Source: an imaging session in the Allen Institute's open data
# Somatostatin cells in visual cortex change their favourite picture when the eye moves, and respond far more to a film

One inhibitory neuron in this mouse's primary visual cortex had two favourite pictures. With the eye turned one way, it responded more than five times as strongly to the first as to the second. With the eye turned the other way, it responded four times as strongly to the second. A single eye movement was enough to make such a cell's response leap or collapse, while an hour of viewing changed its tuning little.

The cell expresses somatostatin (Sst). Cells of this class are often described as a source of broad, pooled inhibition. In this session they were particular about what fell on the retina, they responded about three times as strongly when the animal ran, and most worked far below their capacity through an hour of flashed pictures. That last fact emerged only in the final five minutes, when a film began and cells that had seemed nearly silent doubled or tripled their brightness.

## The circuit and the experiment

Other work has established the outline. Sst cells in the upper cortical layers collect excitation from surrounding pyramidal cells and inhibit their dendrites in return. They tend to prefer large stimuli (Dipoppa et al., 2018, Neuron). The excitatory synapses onto them strengthen during a train of spikes, so their inhibition arrives with a delay (Stachniak et al., 2023, Journal of Neuroscience, in touch cortex). They inhibit, and are inhibited by, a second class of interneuron, the VIP cells.

This Allen Institute recording comes from a five-month-old male mouse whose Sst cells carried the calcium indicator GCaMP6f. One plane was imaged for 75 minutes, 275 micrometres deep, probably in lower layer 2/3. The mouse had been trained to lick when a repeatedly flashed picture changed. On this day the spout was withdrawn and it simply watched, head fixed, on a running disc. The eight pictures were still fairly new, having been seen in only one earlier session.

Each flash lasted a quarter of a second and was followed by half a second of grey. In one hour the picture changed 353 times, and 187 flashes were left out. Five minutes of grey came before and after, and ten showings of a 30-second film ended the session. The mouse ran for three quarters of the picture hour.

Of 27 outlined cells, ten were bright, clear cell bodies. The other 17 were faint and largely followed the surrounding mesh of Sst fibres. The numbers below describe the ten unless stated otherwise. A response is the rise in fluorescence across a flash, as a percentage of resting brightness; its ratios need not equal ratios of firing rate.

All ten cells distinguished among the pictures. A typical cell gave more than half its best response to only two of the eight, and five different pictures were the favourite of at least one cell. Responses were under way about 0.1 seconds after picture onset and peaked near 0.3 seconds.

## A film recruits the cells together as flashed pictures almost never did

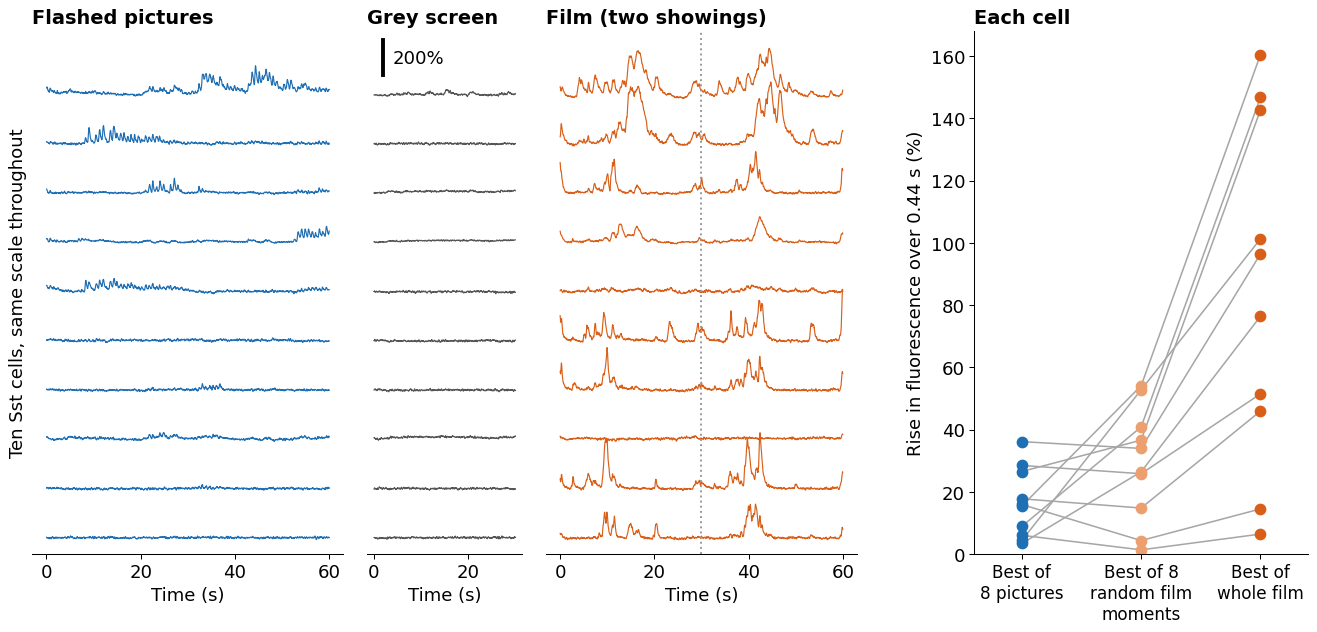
The traces show the same ten cells on one scale; the minute of flashes is busier than average. During the picture hour, the cells spent 1.6% of their time more than 50% above resting brightness. During the film they spent 20% of their time there, and on the grey screen almost none. Five or more cells passed that level together for 44 seconds of the five-minute film, and for half a second of the whole picture hour.

Measured over equal intervals, the median cell rose by 16% to its best picture while the mouse ran, and by 85% at its best moment in the film. The film's advantage within a cell was typically fourfold, but ranged from none to 24-fold. Two cells that managed only 3% and 4% to their best pictures rose by 76% and 103% in the film. Two others gained little or nothing. A cell's strength of response to pictures did not predict its strength in the film (rank correlation 0.03, though among only ten cells).

Much of that peak advantage arises because the film offers many more scenes to choose from. With only eight random moments of film on offer, the typical advantage shrank to 1.2-fold, although four cells kept one of 3.5- to 12-fold. Judged by the brightness reached rather than by the rise, the film still led about threefold, because it kept the cells active.

The bursts were tied to the film's content. A cell's activity on one showing correlated with that on another at a median of 0.69, where chance reached 0.2 at most. Running does not explain the difference: counting only running periods, time above the 50% level was 21% for the film and 2% for the pictures. Nor does a slow rise in excitability, since picture responses were weakest at the end of the hour and the cells were quiet on the grey screen seconds before the film.

One guess is that synapses that strengthen with sustained firing favour a continuous film over a quarter-second flash. But some cells climbed from near rest to their peak within half a second, so a preference for movement or for particular scenes could serve as well. This session cannot separate those causes. It does show that an Sst cell that barely answers flashed pictures can be among the most strongly visual cells in the field.

## Eye position decides which picture a cell prefers

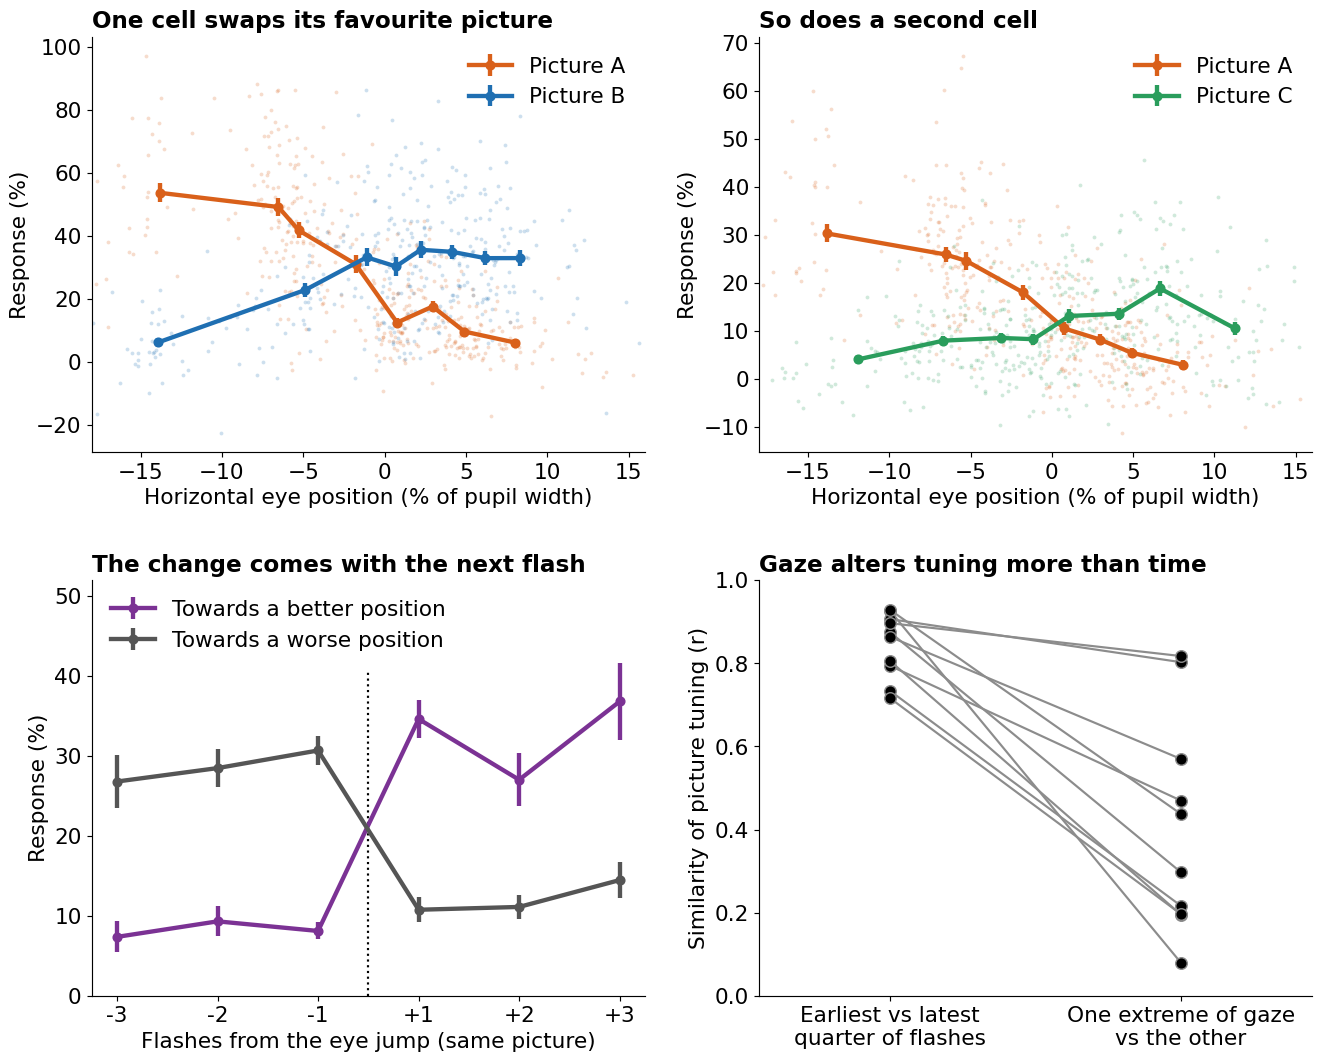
The eye jumped about 16 times a minute, almost purely sideways, and roughly held its new position between jumps. A typical jump moved the pupil by 12% of its own width. The angle was not calibrated here, but jumps measured in other head-fixed mice are on the order of ten degrees (Zahler et al., 2021, eLife).

Those movements rearranged the cells' preferences. The comparisons that follow use only flashes during running, and contrast the quarter with the eye farthest to one side against the quarter with it farthest to the other. Running speed was similar in the two, at 33 and 31 centimetres per second.

The cell in the upper left panel responded to picture A with 50% at one side and 8% at the other. Its response to picture B went the opposite way, from 9% to 34%. The reversal was nearly identical in both halves of the hour. Six of the ten cells changed their favourite picture between the two eye positions. Chance produced about one such change, and never six in a thousand shuffles. A cell's profile across the eight pictures correlated at a median of only 0.37 between the two positions, against 0.96 by chance. Two cells were fairly tolerant, at about 0.8.

The switch was immediate. Sometimes the eye jumped between two flashes of the same picture. In about a tenth of the pairings of cell and jump, it landed at a position that other trials marked as clearly better or worse for that cell. After a jump to a better position, the response rose from 8% to 35% on the very next flash. After a jump to a worse one, it fell from 31% to 11%. The change went in the predicted direction in 83% of 271 such cases, and eight of the ten cells reliably followed such predictions.

Picture identity accounted for 19% of the median cell's flash-to-flash variation, judged on trials set aside for testing. Knowing eye position added 8.5 percentage points, running added 5.3 and pupil size less than 2. Among all 27 outlines, eye position and running mattered about equally. The population's code shifted too. The ten cells identified a single flashed picture 57–62% of the time at a given eye position, but only 32–36% of the time when read by the rule that suited the opposite position. Guessing would give 12.5%.

Arousal or movement of the brain should push a cell's responses to all pictures the same way, so neither readily explains a reversal. The likely cause is simply that each cell sees a limited patch of the retina, and an eye movement brings a different part of the picture into it. Receptive fields were not mapped here, so this is an inference. It agrees with the finding that Sst cells are sensitive to how well a stimulus is centred on them (Dipoppa et al., 2018). Whatever these cells pool from their neighbours, enough spatial detail survives for one eye movement to change which of them supply the inhibition.

## Preferences last the hour, but responses drop abruptly near its end

Time did much less to tuning than gaze did. Between the first and second half hour, nine of the ten cells kept their favourite picture, and profiles during running correlated at 0.94. A harsher comparison, the earliest quarter of flashes against the latest, changed the top picture in four cells, yet profiles still correlated at 0.87. In all ten cells, tuning was more alike across that span of time than across the two eye positions.

Response size held steady for 45 minutes and then fell within a few minutes. For the same picture, eye position and running speed, responses in the second and third quarters of the hour were both 105% of those in the first. In the last quarter they were 68% (95% interval 60–79%). All ten cells fell, five of them reliably, while the surrounding fibres fell only to 86%.

The drop coincided with a change in behaviour. A spell of short, fast sprints ended, and the mouse took its longest rest of the hour, 76 seconds. Responses stayed low when it ran again. Simple drowsiness is an unlikely cause, because the pupil widened by 41% over the hour and the mouse was still running for two thirds of the last quarter.

So sudden a step fits a shift in brain state better than gradual habituation, though that is a guess from a single event. The focal plane also drifted throughout, dimming some cells by up to a third and brightening others by up to about 70%. Both groups dropped, which argues against a purely optical cause without excluding an optical contribution. Sst cells in layer 4 become more active as a stimulus grows familiar over days (Hayden et al., 2021, Journal of Neuroscience), but no such growth appeared within this second session with the pictures.

## Running triples the visual response

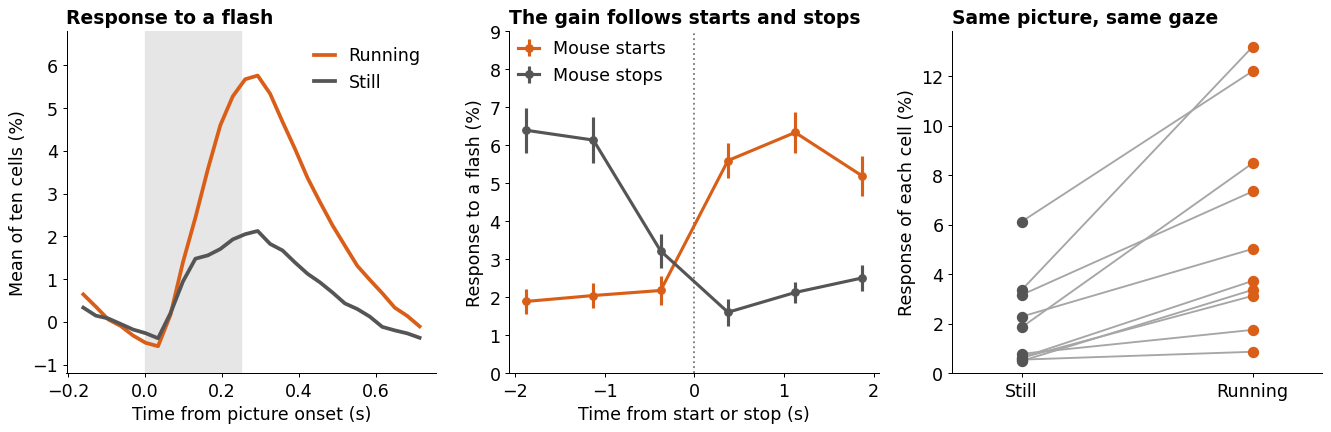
Averaged over all pictures, the cells responded with 2.0% when the mouse stood still and 5.6% when it ran. The eye also rested in a different place during stillness, which could have mimicked a running effect. It did not: for the same picture, eye position and part of the session, running raised responses about threefold (95% interval 2.5–3.5). The increase was reliable in nine of the ten cells and in 26 of all 27 outlines, and none decreased. Individual cells gained between 1.5-fold and sevenfold.

The effect was quick in both directions. The first flash after the mouse set off already drew 5.6%, against about 2% just before. Responses began to shrink as it braked, and within the first second after it stopped they were a third of their running size or less.

Pupil size, the usual index of arousal, accounted for little of this. The pupil was about 11% wider during running, but running still raised responses 2.5- to 3-fold between flashes with similar pupil size. During running at a given speed, an 8% wider pupil left responses unchanged (ratio 1.00, interval 0.90–1.12).

Without a picture, running did little, although it has raised Sst activity on a grey screen in other mice (Dipoppa et al., 2018). Here the median cell was 0.6% brighter during running on grey, and only one showed clear bursts as runs began. The differences among cells, a few percent either way, closely matched their sensitivity to focus drift (correlation 0.89), so these were probably due to the brain shifting slightly.

One well-known model holds that running excites VIP cells, which silence Sst cells. These data side with studies showing that, during visual stimulation, running increases Sst activity (Pakan et al., 2016, eLife; Dipoppa et al., 2018). Running may strengthen the excitation that each picture delivers to Sst cells, from nearby pyramidal cells or from farther away. Neither pyramidal nor VIP cells were recorded, so the route is untested here.

## Some cells need a second flash, and none fills in a missing one

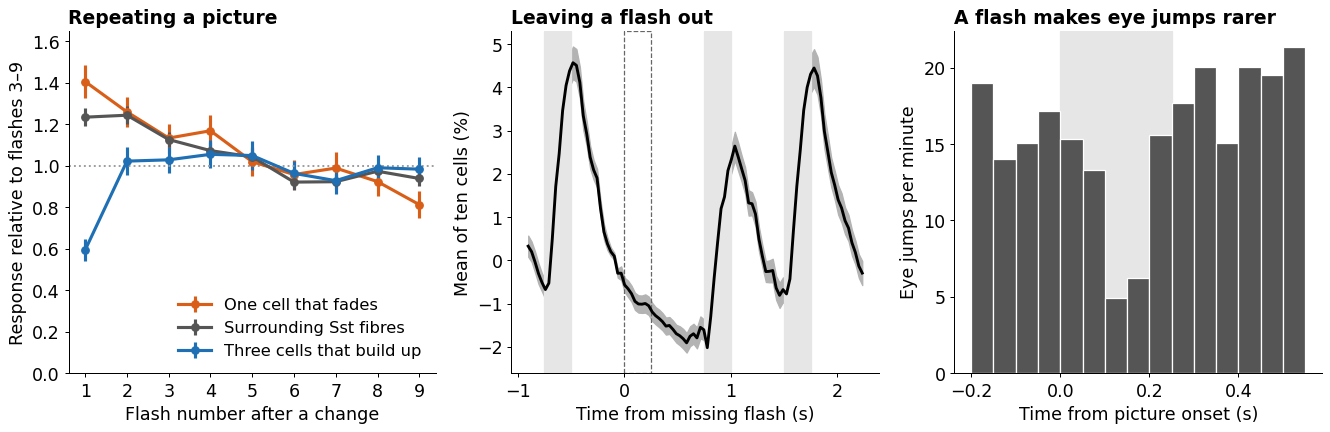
A new picture might be expected to evoke the largest response. In these cells it did not. Allowing for the fading signal of the preceding flash, the first flash after a change drew 92% of the response to the third through ninth flashes (95% interval 84–100%).

That average hid opposite behaviours. Three cells gave only 30%, 53% and 66% of their later response to the first flash, and as a group reached full size by the second. One cell started at 138% and faded over several seconds. The remaining six showed no clear difference. Two of the building cells and the fading cell kept their behaviour in both halves of the session, and when running and eye position were steady. The third building cell was less certain. The build-up also depended on the picture, being clearest for one whose first flash drew about half the later population response.

The surrounding Sst fibres behaved differently from the average cell body. They responded about a quarter more to the first flash than to later ones, and faded over about five flashes. These fibres presumably belong to many Sst cells outside the plane, so the ten cell bodies may not represent all the Sst inhibition delivered at this depth.

Both fading and building Sst cells have been described during sustained visual stimulation, with fading cells in the majority (Heintz et al., 2022, Nature Communications). Here the build-up bridged half a second of blank screen. It could reflect strengthening input synapses, or brief inhibition from VIP cells when the picture changes. Both are guesses. Either would leave the targets of these particular cells less inhibited for the first glimpse of something new.

When a flash was left out, fluorescence simply kept decaying. None of the ten cells rose, and only one faint outline did, by about 1%. The longer rest did not enlarge the next response, which was the same size as before, or about a quarter smaller once the usual carry-over between flashes is allowed for. VIP cells in this task are known to ramp up during omissions, especially with familiar pictures (Garrett et al., 2020, eLife). These Sst cells showed no comparable signal.

No cell was measurably suppressed by any picture, in any of the 216 pairings of outline and picture. One cell dimmed by about 8% during the film, but the resting brightness of several others fell as well, so focus or blood flow may be responsible. Cells this quiet on a grey screen leave little room for calcium imaging to reveal inhibition.

## The pictures act back on the eye and legs

Although nothing was asked of the mouse, the screen shaped the two behaviours that mattered most to its Sst cells. Between 0.1 and 0.2 seconds after each flash began, eye jumps fell to 6 per minute, from 18 per minute in the grey intervals (right panel above). The dip appeared in both halves of the hour. It was absent when the flash was omitted, though only 30 jumps bear on that comparison. It resembles the reflex pause in eye movements that follows a sudden visual event in humans, and may arise in the midbrain circuits that trigger them.

The running mouse also slowed by 5.7 centimetres per second after a picture change, against 1.8 after a repeat. Its visual system therefore registered the changes, even though the Sst cell bodies gave no larger response overall. The film steered running too: about 23 seconds into the clip, the mouse averaged 47 centimetres per second, against 29 for the film as a whole. The cells' largest shared bursts came at other moments, 10 to 13 seconds into the clip and at its very end, at ordinary or low speeds.

## What this suggests about the circuit

In this one patch of one mouse, the picture and the position of the eye determined which Sst cells responded, locomotion set how strongly, and a continuous film recruited them together as brief pictures almost never did. Surprise, in the form of a changed or missing picture, added little in the cell bodies.

One economical reading, untested here, is that these cells report the activity of particular groups of nearby pyramidal cells and return inhibition in proportion. If so, the pattern of dendritic inhibition in visual cortex is redrawn as the eye moves. Some of what looks like noise or unstable tuning in an Sst cell is then a faithful response to an image that has moved on the retina.

